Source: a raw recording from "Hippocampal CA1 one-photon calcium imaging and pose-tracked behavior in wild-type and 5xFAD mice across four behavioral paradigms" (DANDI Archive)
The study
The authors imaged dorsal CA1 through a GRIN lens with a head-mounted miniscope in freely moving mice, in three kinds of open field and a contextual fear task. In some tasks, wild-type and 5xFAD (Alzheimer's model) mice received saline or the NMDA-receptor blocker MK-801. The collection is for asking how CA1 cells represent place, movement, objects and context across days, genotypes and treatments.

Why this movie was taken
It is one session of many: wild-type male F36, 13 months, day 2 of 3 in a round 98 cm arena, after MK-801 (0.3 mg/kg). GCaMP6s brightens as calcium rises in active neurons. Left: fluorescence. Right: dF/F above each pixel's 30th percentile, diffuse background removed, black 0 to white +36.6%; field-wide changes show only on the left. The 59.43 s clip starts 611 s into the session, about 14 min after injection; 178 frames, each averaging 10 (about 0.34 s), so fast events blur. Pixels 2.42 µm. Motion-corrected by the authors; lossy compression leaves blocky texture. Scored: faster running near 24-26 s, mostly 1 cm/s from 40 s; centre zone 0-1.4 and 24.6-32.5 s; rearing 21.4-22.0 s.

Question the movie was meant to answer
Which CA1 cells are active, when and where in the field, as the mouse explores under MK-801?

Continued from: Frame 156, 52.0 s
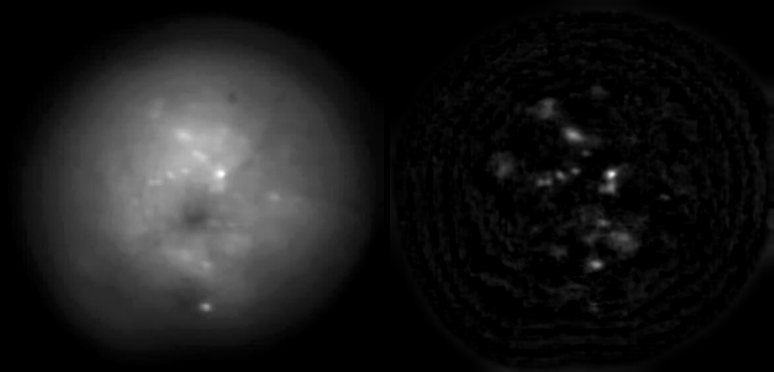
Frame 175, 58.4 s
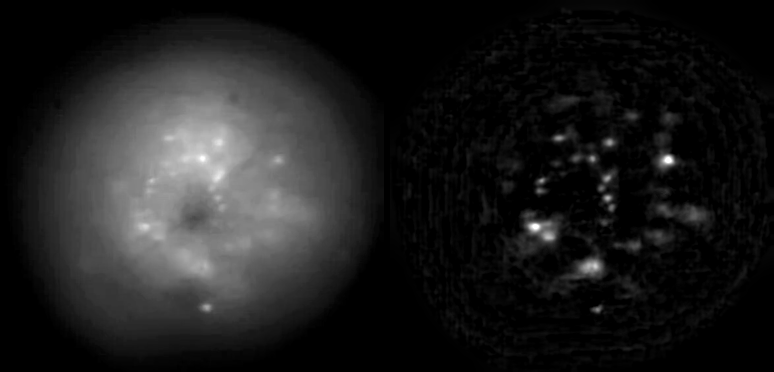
CA1 moves from spaced, single-cell handover to an abrupt broader recruitment near 58.1-58.4 s, at 1 cm/s until 58 s and about 3 cm/s after. The cell that stayed bright at 52.0 s is already dimmer by 53.1 s. By 54.1 s a compact cell nearer the dark patch has jumped, as has one abutting the elongated source; by 56.4 s another beside the patch is bright. This successive activation of close neighbours resembles a sequence, but coincidence is possible.

Toward the isolated baseline cell, a double-lobed source is present by 55.1 s and waxes and wanes to 58.4 s, probably through repeated firing. To one side, a cell switches on at 55.4 s and is bright by 55.7 s, dips near 56.4 s, then strengthens again by 57.1 s, and a close pair of smaller cells farther along that side lights up one after the other between 56.1 and 57.1 s.

At 58.1-58.4 s a strong cell switches on across the field, clear in raw fluorescence, the side cell gains a bright neighbour, and new members join the row beside the patch. These joint onsets fit shared input, possibly including ripples. Whole-field fluorescence has also risen, so a small focus shift may exaggerate the softer sources.

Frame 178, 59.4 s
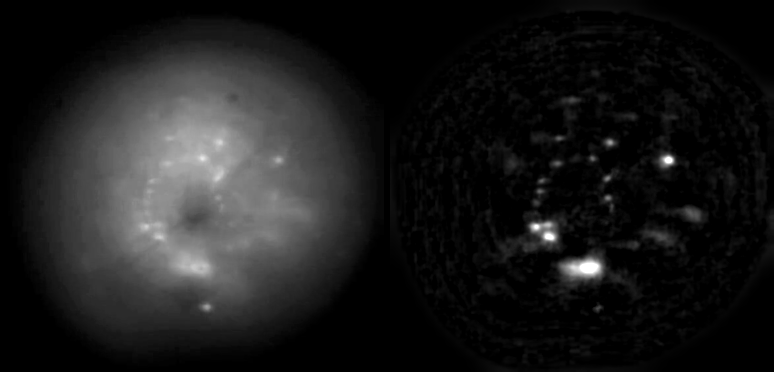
CA1 ends the clip by concentrating activity in two local groups while the broader recruitment of 58.4 s subsides. Beside the dark patch, the bright cell's neighbour jumps by 58.8 s and overtakes it, probably after a burst, as the first cell dims slightly.

Toward the isolated baseline cell, the double-lobed source keeps climbing to 59.4 s, in raw fluorescence too. Its outer lobe extends by 58.8 s and both strengthen together. The second-long rise suggests repeated firing that adds calcium faster than it is cleared. Because the source is much broader than nearby compact cells, it is probably several overlapping or out-of-focus cells, although scattered light may exaggerate their joint rise.

The row across the patch and most soft sources fade, while the strong distant cell dims little. These opposing changes make a uniform focus shift an unlikely sole cause. Selective recruitment therefore continues under MK-801, but without saline the drug's contribution remains unknown.

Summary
CA1 pyramidal neurons probably produced most of the compact signals, although the CAG promoter also allows interneurons. Synaptic input drives their spikes, calcium enters, and GCaMP6s brightens quickly, then fades over seconds as calcium is cleared. Through the clip, activity passed among small, changing groups of cells. One cell responded strongly in two steps at 7.1-9.7 s. Broader recruitment at 12.1-12.8 s, as the mouse slowed, gave way to a strong neighbouring pair near 14.1-14.4 s. Activity waned until 20.1 s, then many cells joined by 22.8 s, around the scored rear and the start of the run. New groups appeared during the centre visit (24.6-32.5 s) and after it. Successive recruitment built to a very bright response at 39.6 s. CA1 quieted by 44.3 s, recovered partly by 47.0 s, recruited abruptly at 58.1-58.4 s and ended concentrated in two local groups. New onsets fell from about 3.9 per second before 40 s to about 1.5 per second from 40 to 58 s. Raw fluorescence of the whole field also sank in slow periods, by about 17% from 16.8 to 19.8 s and 19% from 39.6 to 44.3 s. Quieter neuropil and deeper cells could explain this, but focus or blood-flow changes are not excluded. Staggered onsets and different decays fit selective firing, with shared input probably contributing at times.

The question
Partly. The dF/F frames show which compact sources were active, when, and where relative to the dark patch: the two neighbours beside it at 0.0 s, the pair toward the isolated cell at 14.8 s, the source above it at 39.6 s, and the concentrated groups at 59.4 s. Activity continued during running, after it and at low speed. Field-wide fluorescence followed speed (r = 0.74 over 2 s bins). The relation was also positive in the same mouse without drug (0.55), two other MK-801 mice (0.61, 0.78) and two saline mice (0.17, 0.66), so it is not specific to MK-801. Speed did not alone set recruitment, which stayed brisk at 12-18 s while the mouse was slow. Some sources are probably overlapping cells, and averaging plus the slow indicator blur spike timing. "Where" here means position in CA1: without the mouse's path, place coding is untested. This clip cannot isolate the drug's effect, although another miniscope study reports weaker CA1 fluorescence and more correlated cells after MK-801 (PMC11592077).

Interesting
1. Two compact sources beside the dark patch and one farther below are bright at closely matching positions at 0.0 and 26.9 s, both during centre visits. Centre tuning is doubtful: all three brightened again by 22.8-23.8 s, before entry, and the lower one was as strong at 6.0-6.4 s, by the wall. Test by extracting cells and comparing spatial maps with shuffled data across the session and days, controlling for speed.

2. Half of the ten sources active in the last second, including the strong distant cell and one beside the dark patch, were also active around 13-16 s, when the mouse was slow too. Ensemble reactivation is possible, but the best match to the final pattern (r = 0.36, at 14.1 s) was equalled in 18% of shuffles, and one of these cells was active in four episodes. Test coactivity over the whole session, with simultaneous electrical recording of ripples.

3. The isolated cell stands out in raw fluorescence throughout, its contrast with nearby tissue varying by only about 6%. Its weak dF/F (about 5%) roughly doubles after 37 s, with a brief 22% at 58.1 s, mainly because the surrounding glow falls while the cell dims less. It may have high GCaMP expression, sustained calcium, or be unhealthy or a tonically firing interneuron. The steadiness is clear; its cause is not. Track it across days, then use post-mortem histology with cell-type and nuclear-GCaMP checks.

